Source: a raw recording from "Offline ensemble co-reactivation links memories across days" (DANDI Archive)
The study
The authors image neurons in dorsal CA1 of the hippocampus in freely moving adult wild-type male mice, with EEG/EMG. Mice explore a neutral chamber, get weak or strong foot shocks in another chamber two days later, then are tested in the shock, neutral and a novel chamber; home-cage periods are also imaged. It asks whether reactivation of neuron groups after learning links memories formed on different days.

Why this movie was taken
It is one of many recordings made to follow neurons across sessions, not chosen for its content. It is a test in the shock chamber one day after three 1.5 mA shocks; no shocks here. Neurons express GCaMP6f (AAV1-Syn; brighter when calcium rises), seen by one-photon Miniscope through a GRIN lens. Left: fluorescence, blood vessels dark. Right: dF/F against each pixel's 25th percentile in this clip, -2.7% (black) to +30.7% (white); active neurons are bright spots, but brain movement can outline vessels. 173 frames, 0 to 57.75 s, about 0.34 s apart, each averaging 10 raw frames (30 Hz); 2x2 binning; no motion or bleaching correction. Scale not recorded. Scored from a separate behaviour video: movement highest in the first 8 s; freezing bouts from 9.2 s, longest 20.2-25.3, 28.3-37.0 and 39.2-47.3 s.

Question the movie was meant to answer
Which CA1 neurons are active during the test in the shock chamber, when, and does activity differ between movement and freezing?

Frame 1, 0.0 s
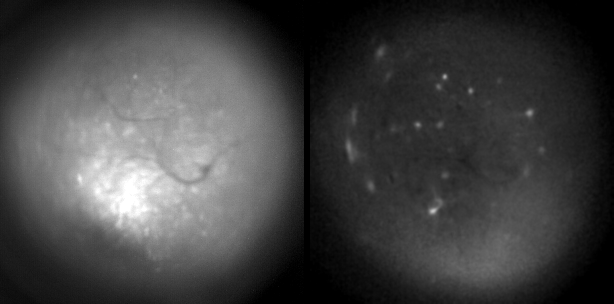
The tissue is dorsal CA1, where densely packed pyramidal cells combine input from CA3 and entorhinal cortex. In other work, small, shifting subsets of these cells fire for particular places and contexts, and cells active during learning tend to be active again at recall. Inhibitory interneurons help keep that firing sparse; the synapsin promoter can label them too, so cell type can't be assigned here. When a neuron fires a burst, calcium enters and GCaMP6f brightens within tens to hundreds of milliseconds, then dims over roughly a second. The test asks which cells the shock chamber recruits a day after conditioning, and whether that changes when the mouse stops moving and freezes.

At the start the mouse is in its most mobile period, and CA1 is sparsely active: about a dozen compact, soma-sized spots stand above their own baselines, scattered among many silent cells. The strongest lies beside a curved signal, perhaps a neighbouring cell or process. The brightest patch of raw fluorescence is mostly not raised in dF/F, so it probably reflects dense expression or out-of-focus label rather than firing. A broad haze on one flank may be summed neuropil activity, though bleaching or a focus shift could also produce it. The stretched signals near the lens margin are probably neurons distorted by the optics or by brain movement.

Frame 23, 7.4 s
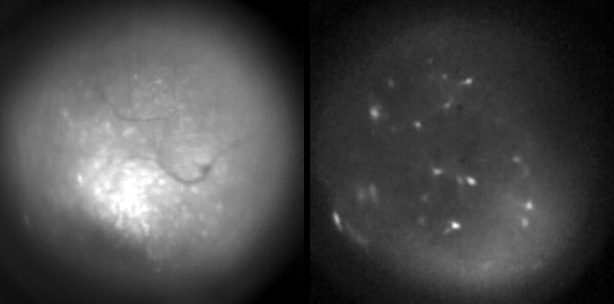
CA1 keeps its activity sparse while continually changing which cells carry it. Vessels stay nearly fixed, so this turnover reflects neurons firing rather than tissue shifting. Near the densely labelled patch, one neuron is bright at 1.3 s and fading at 2.4 s, when a neighbour peaks; by 4.0 s both have dimmed and the field is quiet. Two patch cells with tapering processes that may be dendrites then burst in turn, at 4.4 and 4.7 s, and flank cells join by 5.0 s. The strongest later event is a single neuron between the patch and the vessel, which bursts at 6.4 s and briefly shows forked, dendrite-like processes. By 7.4 s a largely different, more scattered group is active. Such brief transients suggest bursts followed by calcium clearance. One neuron above the patch remains raised in every sampled frame, suggesting repeated firing.

As the mouse is mobile, changing position and sensory input probably recruit successive cells while inhibition limits how many fire, but position isn't available to test this. The flank haze weakens, then strengthens again, so bleaching alone cannot explain it; neuropil activity or focus changes remain possible.

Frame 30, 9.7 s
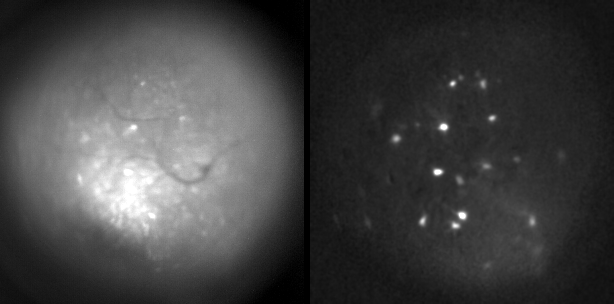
CA1 recruits cells in overlapping waves as the mouse slows toward freezing. A central neuron and one beside the vessel brighten sharply by 7.7 s, two cells in the densely labelled patch by 8.7 s, and several cells farther up by 9.1 s. Most of this precedes the scored freezing onset at 9.2 s, so freezing cannot have triggered it; two more cells appear by 9.4 s. The near-coincident recruitment could reflect shared input or a population burst, but this sampling cannot resolve ripple-timescale synchrony.

The strongest transients also reveal fine branching processes that fade while their somata stay bright. These are probably dendrites filled with calcium by back-propagating spikes; thin branches clear calcium quickly because of their high surface-to-volume ratio. They could be pyramidal basal dendrites or interneuron dendrites. The central soma's two-second signal suggests a large or repeated burst. The flank haze falls as movement declines, fitting less neuropil activity or a focus change.

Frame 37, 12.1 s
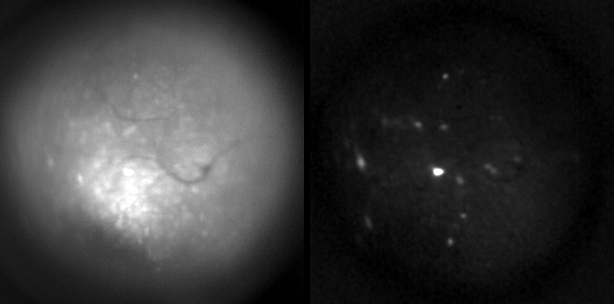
CA1 lets one population wave subside while a few other cells fire in turn. Most neurons bright at 9.7 s dim over about two seconds, as expected when bursting stops and calcium is pumped out. A neuron near the vessel, distinct from the vessel-side cell of 7.7 s, bursts by 10.1 s, briefly filling a dendrite-like process, then fades. A cell at the patch's lower margin and one near the top of the field peak around 11.4 s, and an elongated cell on the far flank follows by 11.8 s.

The neuron at the patch's upper edge is the central cell that lit at 7.7 s. It was dimming when it surged between 10.7 and 11.4 s, so it probably burst again before its calcium had cleared. Several processes radiate from it, then fade by 12.1 s while the soma stays bright, supporting the earlier dendritic reading without revealing cell type.

The 10.1 s burst falls within the 9.2-10.5 s freezing bout, so immobility does not silence CA1, while the 11.4 s surge falls in the gap before the next bout at 11.9 s. Recall-related input is possible but untested. The haze drops in both bouts and partly returns between them, so it follows movement more closely than these somata do.

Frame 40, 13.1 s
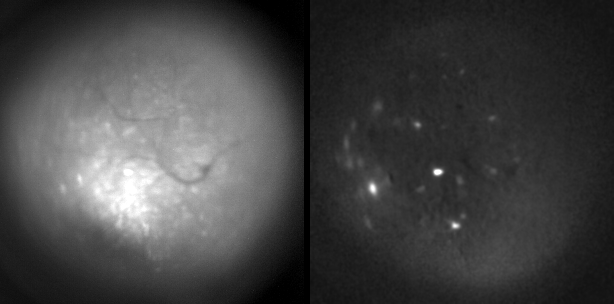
CA1 keeps passing activity to new cells while one neuron holds its calcium high. A cell close beside the one that burst near the vessel at 10.1 s brightens briefly at 12.4 s and is nearly dim by 13.1 s, and the elongated flank cell also fades. A different flank neuron and one low in the dense patch rise by 12.8 s and are brighter at 13.1 s, in keeping with bursts or continued firing over several hundred milliseconds. Their well-separated positions suggest that recruitment isn't confined to one local cluster.

The neuron at the patch's upper edge has stayed bright since its surge, probably through further spikes or slow clearance of a large calcium load, though display saturation could hide some decay.

The short freezing bout of 11.9-12.4 s has just ended, so the two new cells join in the gap before the next bout at 13.7 s. The background rises broadly in the same gap, even toward the dark margins, so brain movement, illumination or focus probably contributes alongside any neuropil activity.

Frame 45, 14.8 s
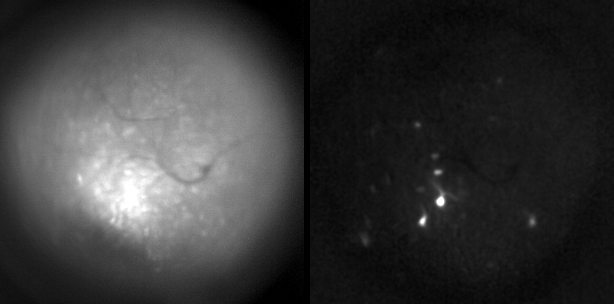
CA1 recruits a cluster of neurons in and around the densely labelled patch, in quick succession, as a freezing bout begins (13.7-15.1 s). One cell there flashes at 13.4 s, before the bout, and is dimmer by 13.8 s. A neighbour lower in the patch then rises and is brightest from about 14.1 to 14.8 s, and a third, between it and the upper-edge neuron, surges by 14.1-14.4 s and stays bright. A neuron on the far side of the field joins at 13.8 s. Most of this firing therefore falls inside freezing. Staggered onsets argue against a single synchronous burst; shared input or chance overlap could explain the grouping.

Processes spread from opposite sides of the lower neighbour and branch from the third cell, and both sets fade before their somata, strengthening the dendritic reading. The far neuron briefly shows a long process pointing inward, perhaps a horizontal interneuron dendrite, but this is a guess.

The upper-edge neuron finally dims, as if its firing has slowed and clearance now dominates. The background haze collapses during the bout while these somata stay bright, so it does not simply track their firing.

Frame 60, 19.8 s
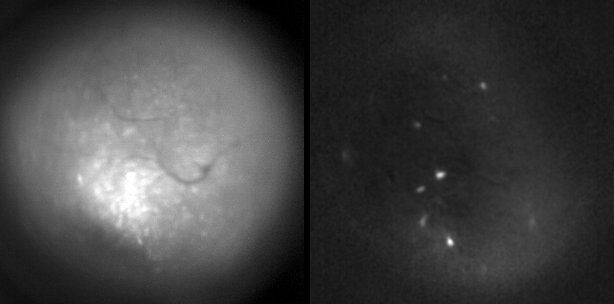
CA1 lets the clustered activity lapse through a freezing bout (15.3-17.5 s), is nearly quiet by its end, then recruits a new group. The brightest of the earlier cells dims steadily, its dendrites first, and is barely raised by 18.8 s, a decay long enough to suggest a large calcium load or tapering firing. Cells near the top of the field rise at 18.1 s, in the gap between bouts, and one strengthens by 18.5 s. At the patch's upper edge, a soma then surges at 18.8-19.1 s, inside a short bout (18.4-19.2 s), with short radiating processes that vanish by 19.8 s, leaving the soma bright. It sits slightly off the earlier upper-edge neuron, so it is probably an adjacent cell. A neuron at the patch's lower margin fires by 19.8 s.

Freezing thus contains both near-silence and a strong single-cell burst, while the lower-margin neuron fires in the gap just before the long bout at 20.2 s. An oval cell beside the patch brightens as the haze returns near 19.5 s, but it also flared at 15.1 s while the haze was low, so it probably does fire repeatedly.

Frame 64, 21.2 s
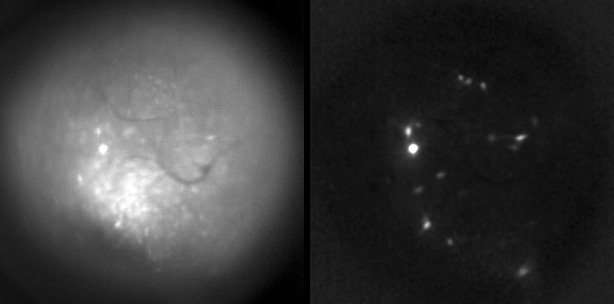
CA1 recruits a new set of widely spaced neurons just as the mouse enters its long freezing bout (20.2-25.3 s). Cells from the last group, such as the one at the patch's lower margin, peak at 20.1 s and then decay. By 20.5 s two neurons above the dense patch ignite, and one is bright enough by 20.8 s to stand out in raw fluorescence, implying a large or repeated burst. A neighbour low in the patch surges with short processes, a far-flank cell rises more slowly, and three cells glow near the top by 21.2 s.

This firing falls inside a bout with known limits, so CA1 is clearly not silent during freezing. Ripple-associated bursts during immobility, or recall-related drive, could recruit these cells, but neither can be identified here.

Near the vessel, an elongated soma and a rounder spot brighten together, joined by a thin process. The process and round spot fade first, so they may be one cell's dendrite, though two cells remain possible. The haze collapses during this recruitment, again dissociating it from somatic firing.

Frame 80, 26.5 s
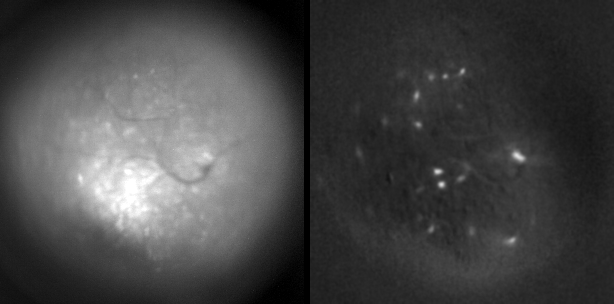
CA1 lets its freezing-onset group fall silent, runs nearly quiet through the rest of the bout, then recruits many cells after the bout ends at 25.3 s. The brightest neuron above the dense patch decays over two to three seconds, while the vessel-side pair is almost gone by 22.2 s. Smaller calcium loads or an earlier end to firing could explain that difference. Freezing still permits isolated events: two cells near the top are bright at 22.8 s, and a patch neuron that had faded flares again at 24.8 s, with a short process that vanishes before its soma.

By 26.5 s more than a dozen cells are raised, led by a neuron beside the vessel, distinct from the earlier elongated one, and two in the patch. Renewed movement and sensory input may drive this wave. The haze and vessel outlines also return, so brain movement or defocus could create some weaker spots, though the strongest cells are probably firing. One bout cannot establish that freezing suppresses activity.

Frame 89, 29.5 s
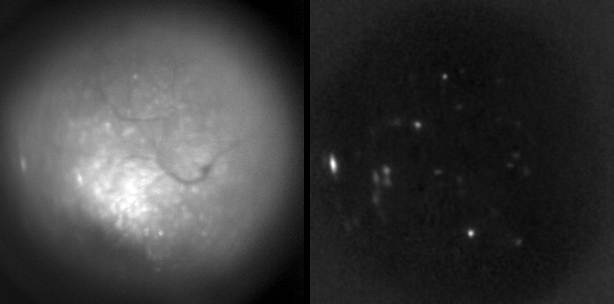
CA1 hands the between-bout wave from neurons by the vessel and in the patch to cells on the far flank, then falls toward quiet as freezing resumes at 28.3 s. A neuron low in the patch peaks at 26.9 s and dims by 27.5 s, whereas the vessel-side neuron peaks near 27.2 s and fades more gradually. Many flank neurons, stretched by the lens margin, light by 27.2 s with a cell above the vessel-side neuron. A cell below the patch is intensely bright by 28.2 s. A flank neuron rises from 28.2 s and keeps climbing until 29.5 s, well into the bout, bright enough to show in raw fluorescence.

Most cells were recruited before this bout, as before 9.2 s, whereas at 20.2 s the larger group fired just after onset, so recruitment has no fixed phase relative to freezing. The grouped flank firing could reflect shared input, though vessel outlines at 27.2 s show brain movement that may add weaker spots. Streaks around the climbing neuron fade before its soma, so they may be dendrites or neighbouring processes. By 29.5 s a few somata stay bright, including a top cell that joined at 28.9 s, within the bout.

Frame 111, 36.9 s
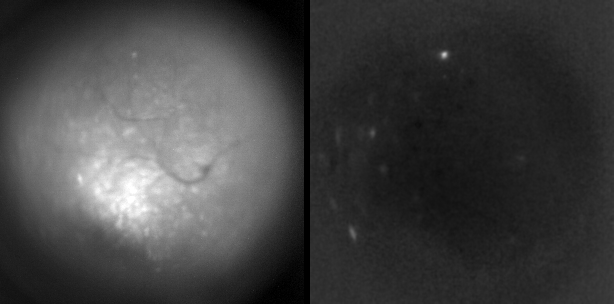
CA1 keeps firing within the freezing bout (28.3-37.0 s), but with fewer cells, some of which are recruited more than once, and a fresh flank group fires before the bout ends. Near the top of the field, a neuron that was moderately bright in the previous long bout bursts by 30.9 s, strongly enough to show in raw fluorescence. Its radiating processes are gone by 31.9 s while the soma is still raised, again fitting dendrites that clear calcium faster. The flank neuron decays about half as fast (time constant near 1.7 s against 0.9 s), so it may buffer calcium more strongly or keep firing.

A neuron at the patch's edge is bright at 30.9 s, dim at 31.9 s and bright again at 33.2 s. One top cell bursts at 33.6-33.9 s and is fading through the near-silence at 34.6 s; an adjacent cell fires at 35.6 s, then the first again at 36.6 s. Local inhibition could produce such alternation, but these few events could also be independent bursts.

From 35.6 to 36.3 s several flank neurons light in turn while the background stays low and the tissue is still, so this is firing during immobility rather than brain movement. The broad haze returning at 36.9 s reaches the dark margins, so it isn't evidence of renewed firing.

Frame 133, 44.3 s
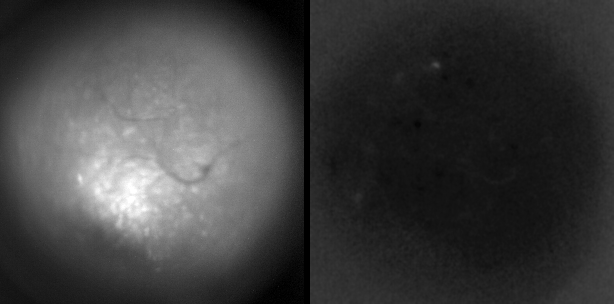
CA1 fires another broad wave once freezing breaks at 37.0 s, then falls nearly silent as the mouse settles into the next long bout at 39.2 s. By 37.6-37.9 s many flank cells are raised, along with the strong neuron below the dense patch, which also fired at 28.2 s, and another on the far side. An elongated soma at the patch's lower margin takes over from 38.6 s and a neuron at its upper edge from 38.9 s, during a brief bout (38.5-39.0 s), and both lead at 39.3 s. Their processes are gone by 40.6 s while the somata persist, so the dendritic reading holds.

The far-side neuron dims at 39.3 s but is bright again by 40.3 s, so it probably bursts anew during freezing. By 44.3 s little remains except one of the two adjacent top cells, faintly raised at 42.0 s and again now.

Three long bouts now contain near-silence, strengthening the link between sustained immobility and sparse recruitment, though decay from the preceding waves contributes. The neuron above the patch, raised through the first half minute, has lain flat and slightly below its baseline since about 35 s. Its raw brightness over its surroundings is about a fifth of its earlier level, a change too abrupt for bleaching, so it has probably stopped tonic firing.

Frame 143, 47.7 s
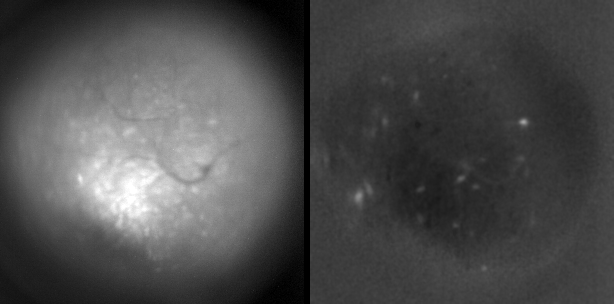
CA1 stays nearly silent through most of the long freezing bout, then recruits cells again before it ends at 47.3 s. A patch neuron bursts alone at 45.0 s with a faint process, is half-dimmed by 45.3 s and is gone by 46.0 s. By then upper-flank cells and a top cell, just below the adjacent pair, have fired. A largely different flank group lights at 46.3 s, weakens by 46.7 s and mostly fades by 47.0 s. Such small, brief calcium loads imply few spikes per cell. The background stays low through this regrouping, as it did when flank cells fired at 35.6-36.3 s, shortly before the previous long bout ended, so it is unlikely to be brain movement. Ripple-associated bursts or a shift in brain state before movement could drive it, but neither can be identified here.

After freezing ends, about a dozen cells are raised at 47.7 s, led by a far-side neuron already rising at 47.0 s, and the patch neuron has fired again by 47.3 s. Background rises too, so defocus may add weaker spots.

Recruitment before 47.3 s also shows that sparseness need not last throughout a bout.

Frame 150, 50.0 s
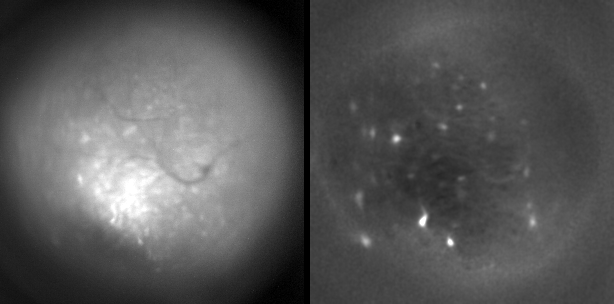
CA1 builds a stronger, changing wave after the long freezing bout, in the interval of renewed movement (47.3-50.1 s). The far-side neuron fades by 49.0 s as one at the patch's upper edge, beside the vessel, surges at 48.0 s. Its forked processes are lost by 49.0 s, before its soma dims, as expected of dendrites. A patch neighbour fires by 48.3 s, and a flank cell outside the patch peaks around 49.4-49.7 s.

Two neurons at the patch's lower margin then become bright enough to show in raw fluorescence, but by different routes. One climbs from 49.0 to 50.0 s with a tapering process, suggesting accumulating spikes; the other appears abruptly after 49.7 s, suggesting a compact burst. The second also fired at 11.4 and 19.8 s, so it is a recurrent participant. Two adjacent far-side cells peak in succession.

As in the earlier gaps between long bouts, recruitment is broad. Body movement in this interval is the highest since about 27 s, so renewed movement and sensory input are plausible drives. Faint vessel outlines at 50.0 s make the weakest spots less certain.

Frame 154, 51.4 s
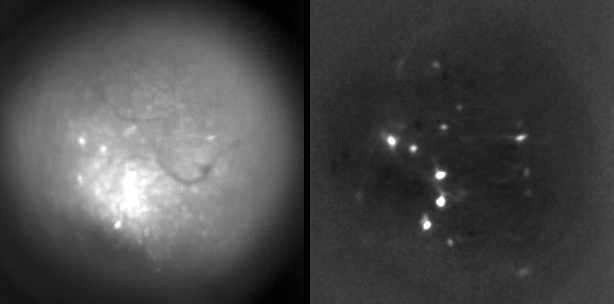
CA1 concentrates the wave into a few very strongly firing neurons, mostly in and around the dense patch, just as the mouse freezes again (50.1-52.2 s). A cell above the patch surges by 50.4 s. By 50.7 s at least four more have ignited: two stacked patch neurons, one above the patch and the elongated cell near the vessel. Another outside the patch follows by 51.0 s, just beside a cell that peaked at 50.0 s. Several onsets within about 0.35 s suggest shared excitatory drive or a population burst, though this sampling cannot identify a ripple.

Several of these cells also fired together at the start of the 20.2 s bout: the lower-margin neuron and a far-side cell first, then about 0.7 s later the cell above the patch, the elongated cell with its process and round spot, a low patch neighbour and a far-flank cell. The same group, in much the same order, exceeds chance overlap, so it behaves like a recurring assembly.

Fine processes spread around the two patch neurons and inward from the elongated cell, then fade by 51.4 s while the somata stay bright, as expected of dendrites. The low neighbour lights against the earlier climbing neuron and outlasts it. The haze falls as freezing sets in, along with many weak flank spots, so some may have been defocus.

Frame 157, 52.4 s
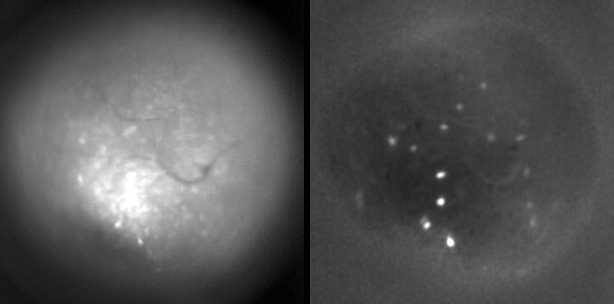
CA1 lets most of the last wave decay while a single neuron launches a new burst. The compact-burst neuron at the patch's lower margin is still faintly raised and dimming at 51.7 s. It climbs by 52.0 s and surges by 52.4 s with short radiating processes, bright enough to show in raw fluorescence. Its rise over two samples suggests spikes accumulating, and its return shows that a cell can be recruited again within about two seconds. The climb begins at the end of the 50.1-52.2 s freezing bout, so it doesn't depend on the mouse having resumed movement.

The cells above and outside the patch and the elongated neuron drop sharply by 52.0 s, whereas the two stacked patch neurons lose their processes but barely dim at the soma. They started together, so the stacked cells probably carry larger calcium loads, clear calcium more slowly or keep spiking; both sit at the display ceiling here, so their early decay can't be read.

A few weak cells appear at 52.4 s just as the background rises and the vessel is outlined, so defocus or brain movement could account for them.

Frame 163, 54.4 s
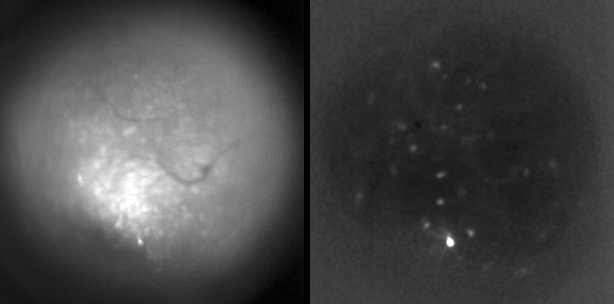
CA1 lets the synchronous wave drain away while one neuron at the patch's lower margin bursts yet again. After its 52.4 s surge, this cell loses its processes by 52.7 s and is only faintly raised by 53.7 s. It reignites by 54.1 s and is brighter still at 54.4 s, with processes radiating from the soma and the cell standing out in raw fluorescence. This is its third burst at two-second spacing (50.4, 52.4 and 54.4 s in raw fluorescence), too few to call a rhythm. The latest falls in a freezing bout (53.9-55.2 s), so continued movement isn't required. Repeated excitatory drive or high intrinsic excitability could favour it. The neuron below the patch flashes at 54.1 s and dims as its neighbour climbs, so any shared input was brief.

The two stacked patch neurons fade gradually, still visible almost four seconds after onset. Off the display ceiling, they decay with time constants near 1.5-1.7 s, about twice those of the elongated cell and the lower-margin neuron. They decayed just as slowly after 15.8 and 19.8 s, which favours a lasting cell property such as strong calcium buffering over continued spiking.

Elsewhere, a flank group beyond the patch brightens from 52.7 to 53.4 s, and a top cell joins at 53.0 s. Both weaken soon after, consistent with modest bursts.

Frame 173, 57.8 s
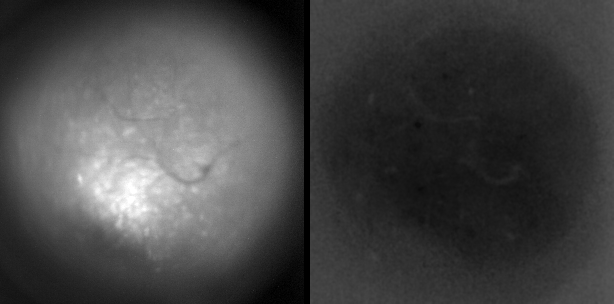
CA1 ends the recording nearly silent, as the mouse freezes again and the last wave drains away without replacement. The neuron bursting at the patch's lower margin loses its processes by 55.1 s, while its soma stays bright through 55.4 s, dims by 56.1 s and is almost gone by 57.1 s. It doesn't burst again about two seconds later, so the earlier spacing was probably not a sustained rhythm. The two stacked patch neurons remain faintly raised until about 57.1 s, more than six seconds after onset, along the same slow decay they showed earlier in the recording, which favours strong calcium buffering over tapering spikes.

Recruitment becomes weak and scattered: a few cells near the vessel flash at 56.1 s, a flank neuron rises by then, and a top cell fires briefly at 56.7 s. The mouse is scored as freezing for 53.9-55.2 and 55.6-57.7 s, with almost no body movement in the second bout, so this quiet matches the sparse stretches of the earlier long bouts. Less excitatory drive or stronger inhibition during immobility could explain it.

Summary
Dorsal CA1 works by sparse, shifting recruitment: excitatory input drives small groups of neurons to burst while most stay silent, probably restrained by inhibition. GCaMP6f reports each burst as a fast calcium rise and a decay over about one to several seconds. About a dozen cells were active at the start, and their membership changed continually while the mouse was mobile. Waves preceded or accompanied freezing near 9.2, 13.7 and 20.2 s. Long bouts grew sparse, with near-silence around 34.6 and 44.3 s. Broad waves returned after 25.3 s, after 37.0 s and from about 47 s. The strongest group burst, at 50.4-51 s, fell inside a freezing bout (50.1-52.2 s) and reused cells that had fired together at 20.5-20.8 s. One neuron at the patch's lower margin burst at 50.4, 52.4 and 54.4 s. CA1 was nearly silent by 57.8 s, during freezing. During strong bursts, fine processes faded before their somata, as expected of dendrites clearing calcium quickly. The background haze rose with body movement, so it is a poor guide to firing.

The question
Largely answered for this field. The movie shows which neurons brighten and when: scattered cells at 0.0 s, upper-edge and flank neurons at 13.1 s, a far-flank cell at 29.5 s and lower-margin neurons at 50.0 s. Activity does differ: new transients start about 2.4 times per second during freezing and 6.4 times per second outside it, a gap larger than chance alignment would usually give, and recruitment rises with body movement. Freezing isn't silence: cells fire at 14.4, 21.2, 30.9, 36.3, 46.3 and 50.7 s. In this mouse's neutral-chamber recording, where it hardly froze, recruitment did not follow the amount of movement, so being immobile may matter more than how vigorously it moves. Limits: one mouse, one minute, transients that outlast state changes, and weak spots affected by brain movement. Without cells matched across sessions, the movie cannot show context specificity or memory reactivation.

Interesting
1. A group of cells recurs. Seven neurons active at 19.8-20.8 s, around one freezing onset, fired again at 49.7-50.7 s, around another, in much the same order. The overlap exceeds chance in this clip. An assembly tied to freezing onset, or to a place the mouse revisits, could explain it. Confidence is moderate that the group recurs, low for any link to freezing: there are two events, it did not recur at other bouts, and weaker recurrence appears in the home cage. Position and many more bouts would test this.

2. Recruitment resumes before long bouts end: flank groups fire at 35.6-36.3 s before 37.0 s, and at 45.7-46.3 s before 47.3 s, with steady tissue and low haze. CA1 could be changing state before movement, or ripples could be recruiting cells. Confidence is low to moderate, from two of three long bouts. Aligning many bout endings to EEG/EMG, with local hippocampal recording for ripples, would test it.

3. Calcium decay is a property of the cell. The two stacked patch neurons decay with time constants of about 1.7 and 1.4 s in each of two episodes, and the elongated cell near the vessel with 0.7 s in both. Calcium buffering, indicator level or cell type could explain this better than continued spiking. Confidence in the difference is moderate to high, in its cause low. Spike recordings and interneuron-specific labelling would separate these.

4. One neuron may lose sustained activity. The cell above the patch is raised from 0.0 s to about 33 s, then flat and slightly below baseline to the end. Bleaching should be gradual, so tonic firing probably stopped, perhaps with place or arousal. Confidence is moderate. Motion-corrected traces across sessions would test this.

